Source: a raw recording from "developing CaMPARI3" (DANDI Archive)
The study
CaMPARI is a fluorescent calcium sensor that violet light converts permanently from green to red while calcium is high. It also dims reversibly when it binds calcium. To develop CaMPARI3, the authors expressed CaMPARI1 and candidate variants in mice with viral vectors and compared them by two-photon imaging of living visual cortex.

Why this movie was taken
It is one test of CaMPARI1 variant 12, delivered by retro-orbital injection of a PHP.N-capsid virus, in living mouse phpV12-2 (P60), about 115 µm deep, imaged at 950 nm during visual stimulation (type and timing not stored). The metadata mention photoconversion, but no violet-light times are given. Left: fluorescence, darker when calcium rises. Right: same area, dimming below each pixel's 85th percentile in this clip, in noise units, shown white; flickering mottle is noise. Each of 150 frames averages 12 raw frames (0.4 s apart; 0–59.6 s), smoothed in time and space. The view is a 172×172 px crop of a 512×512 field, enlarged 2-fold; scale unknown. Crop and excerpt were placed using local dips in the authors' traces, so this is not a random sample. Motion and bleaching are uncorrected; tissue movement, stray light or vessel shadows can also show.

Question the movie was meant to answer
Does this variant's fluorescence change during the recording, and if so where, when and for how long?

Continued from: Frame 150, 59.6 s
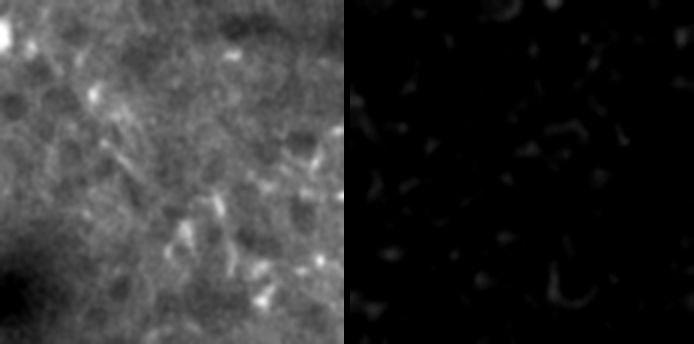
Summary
Neurons in superficial mouse visual cortex carry variant 12 throughout a dense neuropil, with brighter, probably dendritic, processes and sensor-poor spots that are probably somata or nuclei. When calcium enters through channels and receptors, calcium-loaded calmodulin should shift the sensor to a dimmer state; as calcium is cleared and leaves the sensor, brightness should return.

The neuropil dimmed broadly by about 1 to 2% and recovered several times, with low points near 1.2, 9, 14, 17.6 and 47.2 s and a shallower one from about 52 to 55 s. An upper-edge site with no visible process dimmed by about 9% near 14 s and again at 17 to 18 s. The strongest local signals came from the labelled structure above the long oblique process: a crescent that dimmed by about 10% at 28.0 s, a weaker dip of about 6% at 36.4 s, and a rounded area that dimmed by about 7% at 55.2 s. No resolved soma dimmed as a unit. Processes and soma-like spots kept their positions and pattern throughout, so appreciable sideways or depth movement was not found.

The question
Yes, at one site with good support. Variant 12's fluorescence changes most clearly at the labelled structure above the long oblique process, near 28 and 55 s, with a probable smaller event near 36 s. The first fell within about 1.5 s, was half recovered about 2.6 s after its low point, and was back near its bright level by about 34 s. The last began near 52 s in step with a shared dimming, deepened to 55.2 s and was over by about 58 s. Frames at 26.4, 28.0, 30.4 and 34.0 s, then 52.4, 55.2 and 58.0 s, show this best. These are probably calcium: the site fell several times further than its surroundings, did not move, and recovered at a rate close to the calcium release of purified CaMPARI1, whose half-time is near 2.4 s (PMC6202339). The shared neuropil dimmings, lasting about two to five seconds, are ambiguous between calcium and absorption by blood. Without stimulus times, no visual response can be claimed, and neither permanent photoconversion nor its absence can be judged.

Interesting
1. One labelled site dimmed near 28, 36 and 55 s, always most at the same upper clump. It could belong to one repeatedly active cell or dendrite; in another recording from this mouse, at 80 µm, a compact cell-sized body dims repeatedly by about 13% and also recovers over several seconds. I am fairly confident of local activity but unsure of the compartment. Imaging several depths with a calcium-insensitive marker and known stimulus times would test this.

2. Most of the neuropil's shared dimmings were about twice as deep beside the probable vessel, whose shadow broadened slightly whenever the field darkened. Blood absorption is a strong candidate: in mouse visual cortex, drifting gratings lower even calcium-insensitive GFP signals, and wider vessels go with lower fluorescence (PMC12119086). My confidence in calcium is low. Recording running, pupil size and vessel diameter, and comparing a calcium-insensitive CaMPARI mutant, would separate these causes. In one other recording of the study, from another mouse and variant, the whole field dims about every 8 s, which could be stimulus timing; here such a rhythm is only weakly suggested.

3. The neuropil brightened by about 1.7% between the first and last ten seconds, opposite to simple bleaching. Slow depth drift is unlikely, since the tissue's pattern at the end matches the start as well as neighbouring periods match each other. Falling resting calcium, or less blood above the plane, as arousal changes are guesses. A reference fluorophore would test them.

